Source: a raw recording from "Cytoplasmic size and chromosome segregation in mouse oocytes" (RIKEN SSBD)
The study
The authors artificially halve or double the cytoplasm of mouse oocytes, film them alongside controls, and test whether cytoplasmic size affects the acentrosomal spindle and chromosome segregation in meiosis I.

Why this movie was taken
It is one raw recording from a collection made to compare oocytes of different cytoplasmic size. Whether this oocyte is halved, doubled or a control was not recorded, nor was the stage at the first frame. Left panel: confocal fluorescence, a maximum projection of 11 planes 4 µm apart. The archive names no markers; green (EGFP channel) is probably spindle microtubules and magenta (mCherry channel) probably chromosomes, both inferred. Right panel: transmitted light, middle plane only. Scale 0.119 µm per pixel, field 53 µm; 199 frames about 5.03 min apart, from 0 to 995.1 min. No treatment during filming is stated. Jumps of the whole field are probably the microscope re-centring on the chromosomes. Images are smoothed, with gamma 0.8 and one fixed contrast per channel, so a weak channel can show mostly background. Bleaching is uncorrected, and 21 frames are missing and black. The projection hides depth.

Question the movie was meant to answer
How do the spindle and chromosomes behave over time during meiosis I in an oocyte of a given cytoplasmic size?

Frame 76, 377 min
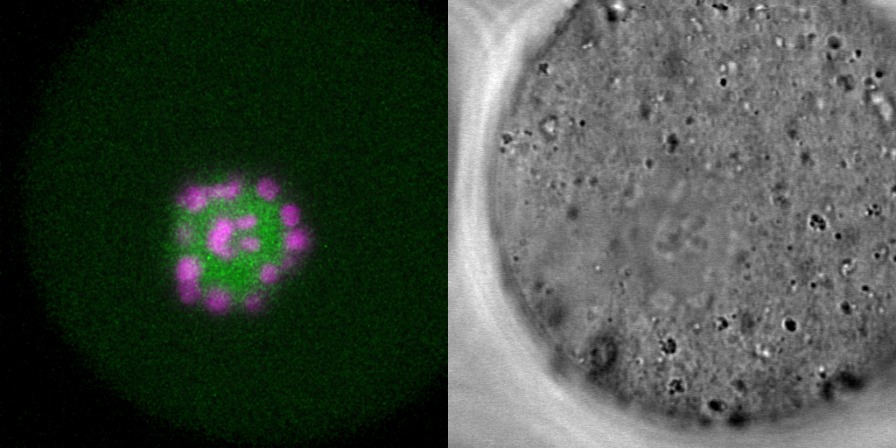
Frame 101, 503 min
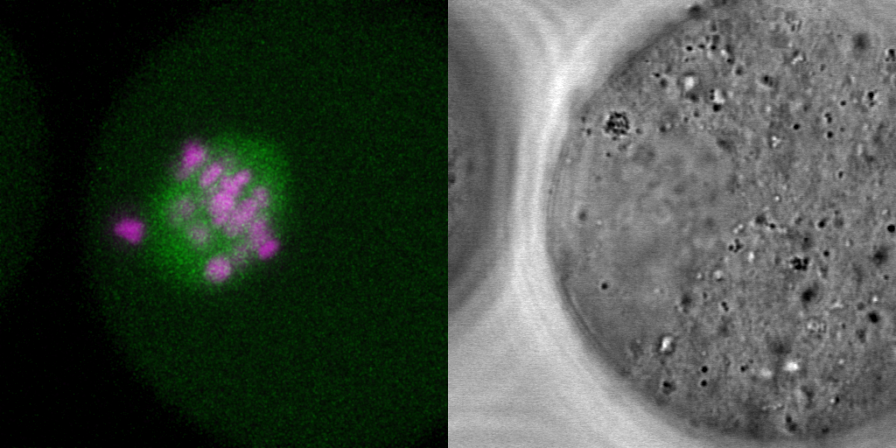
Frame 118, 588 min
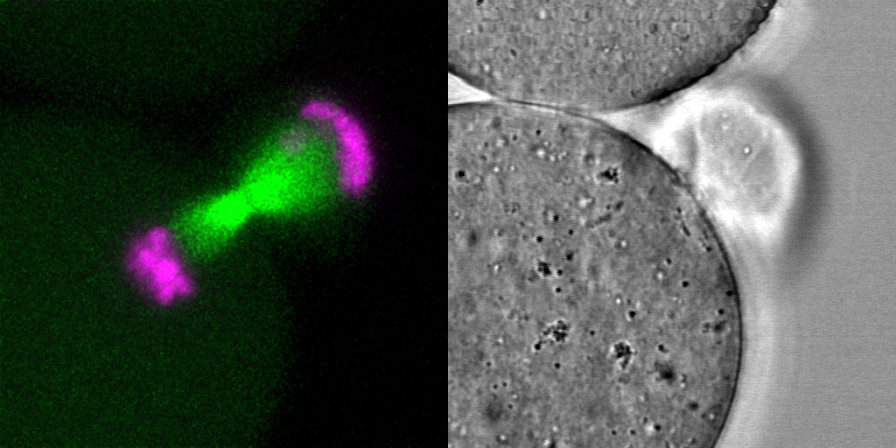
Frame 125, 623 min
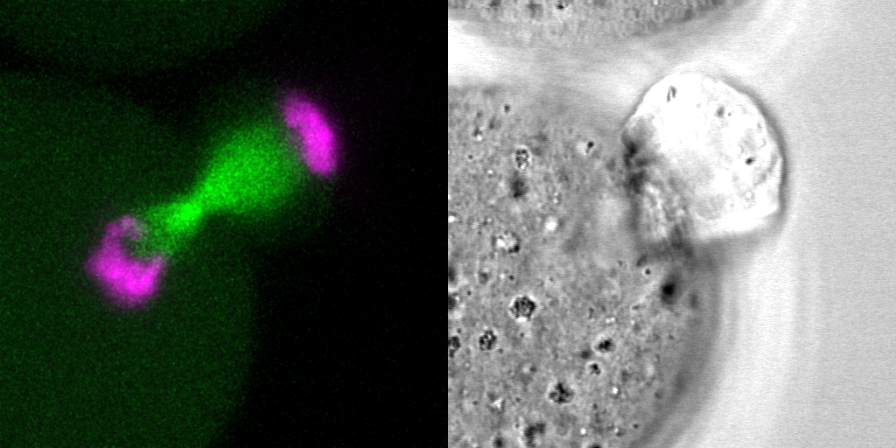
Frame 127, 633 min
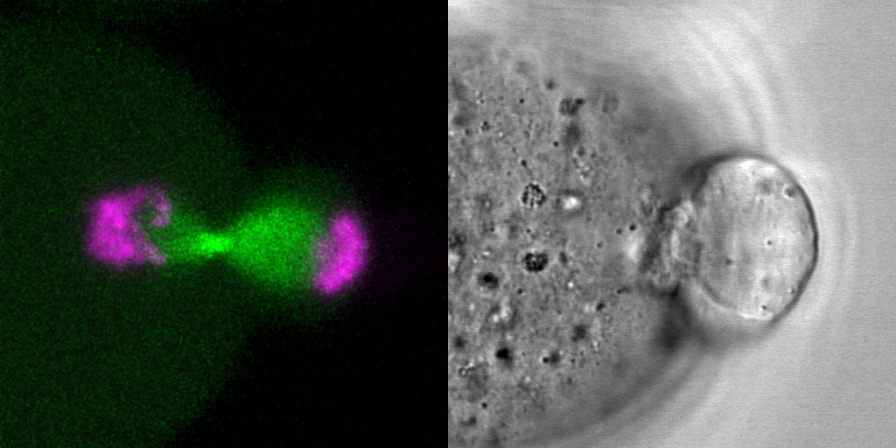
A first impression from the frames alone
A probable whole bivalent sits beyond the spindle pole for about 45 min, then rejoins the plate within about 10 min. Frames: the body stands 10-12 µm from the plate at 482-528 min, outside the main signal of the probable microtubule marker. It lies over the spindle at 533 min and close to the plate at 538 min. The plate is edge-on with much the same projected tilt at 508 and 538 min, so a change of viewing angle is a weak explanation for the return. Established: polar chromosomes can be carried to the plate by plus-end-directed kinesins, and oocytes have a tolerant spindle checkpoint. Inference: a sparse microtubule bundle below detection captured the bivalent, or error correction released and recaptured it. The long wait and quick return suggest a capture event rather than slow drift.

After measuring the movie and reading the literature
Stray chromosome rejoins the plate before egg division
In one mouse egg cell, a probable chromosome pair stood just outside the visible spindle, beside one of its ends, for about 45 minutes and then joined the other chromosomes roughly half an hour before they separated.

What decides the mechanism cannot be tested here. The archive copy has no z-stacks and no kinetochore, motor or checkpoint marker, and the direct search for a microtubule bridge found none. What follows is one event in one of four movies.

Seen: late in meiosis I, a bivalent-sized body stands 9-12 µm from the plate at 482-528 min. Its centre is outside the green spindle outline in 10 of 10 frames at the 40% and 25% thresholds, and in 7 of 10 at the most permissive one. By 538 min it lies next to the plate, and homologues are apart at 568 min.

Could image handling make this? A maximum projection hides depth, so all distances are minima and the body may be above or below the spindle end. The return is hard to explain this way, because the plate is then thinner and the spindle longer. Two missing frames and an end-on view hide the start. No averaging across cells is involved.

Three results narrow the first description. The body is beside the pole, passing its level in only 1 of 10 frames. The distance declines from 508 min before the fastest step, 2.9 µm in 5 min. The spindle itself travels across the cell over this period, and the body does not clearly follow it at frames 97-104; the two move together in only two steps, 104-106, before closing.

The favoured explanation, inferred, is late congression by ordinary spindle forces. Another bivalent was still off the plate. Prior weak attachment and new capture, the first reader's proposal, are about equally compatible. Flow, actin or rolling of the oocyte remain possible; rolling could not be tested. A bridge fainter than about 3.5 grey units would have been missed.

Viewed frames of three other movies show no equally late chromosome outside the spindle, but all three show early pole-proximal bivalents that later align. The automatic search was not specific. One oocyte gives no frequency and says nothing about cell size.

The source abstract covers biorientation efficiency and anaphase with misaligned chromosomes; the full paper was not available. The nearest opened paper reports chromosomes off the plate in 15-21% of control mouse oocytes 30 min before anaphase, and movement of distant chromosomes along the spindle is established. Only the measured path of this one bivalent is left as new. Anaphase followed the return, so the movie offers no evidence for a tolerant checkpoint, on which the papers opened disagree.

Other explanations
Within late congression: (a) already weakly attached, about 40%. For: moves with the spindle in 2 of 2 steps at frames 104-106, before the main closing. Against: 97-104 does not show it. (b) Newly captured at about 513-528 min, the first reader's reading, about 35%. For: the body moves differently from the spindle until 104, then follows and closes. Against: no visible link, and the distance already declines slowly from 508 min.
Carriage by flow, actin or rolling of the whole oocyte, bringing the body to the spindle: about 15%. For: both body and spindle move fastest at 104-108 (net 16.2 and 10.8 µm in x). Rolling would move both together and could not be tested: granule matching gave r of 0.15 at most. Shared error in the fitted cell centre (bootstrap SD 0.06-0.48 µm) also adds false co-movement, but is smaller than those steps. Against: flow alone does not explain closing from 9.0 to 6.1 µm and joining the plate.
Projection or rotation only: about 5%. Against: plate thinner and spindle longer at the return. 
Debris, univalent or a neighbour's chromatin: about 5%. Against: 3.7 µm or more inside the cell outline, bivalent-like signal, joins the plate. A large univalent is not excluded.

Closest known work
Nearest: PMC7125192 (opened, passages). Live mouse meiosis I: 15% and 21% of control oocytes have at least one chromosome away from the plate 30 min before anaphase, more in soft oocytes. Same: a stray chromosome shortly before anaphase. Differs: here one returns in time and its path is measured.
PMC5372006 (opened, passages): review; in mammalian oocytes, chromosomes far from the equator slide along spindle microtubules to the belt. Differs: here late and outside the visible spindle.
PMC12457643 (opened, passages): same laboratory; congression along the spindle surface, and misalignment after Kif11 reduction.
PMC3898714 (opened, passages): weak checkpoint response to a few misaligned bivalents.
PMC3220673 (opened, passages): argues for a robust checkpoint response.
PMC7253481 (opened, passages): Prc1 loss increases misalignment.
Left as new: only the measured path of one bivalent. Kitajima et al. 2011 was not opened.

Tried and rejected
- Co-movement with the spindle over the whole excursion: tested and not supported at frames 97-104; y correlation -0.28. All-step x correlation is 0.88, y 0.30, driven by frames 105-108.
- Green bridge: absent in two tests; detection limit about 3.5 units.
- Outside at any threshold: fails in 3 of 10 frames at 15%.
- Rolling of the oocyte: not testable by granule matching.
- Tracking back before frame 97: identity ambiguous.
- Automatic outlier search in other movies: not specific enough alone.

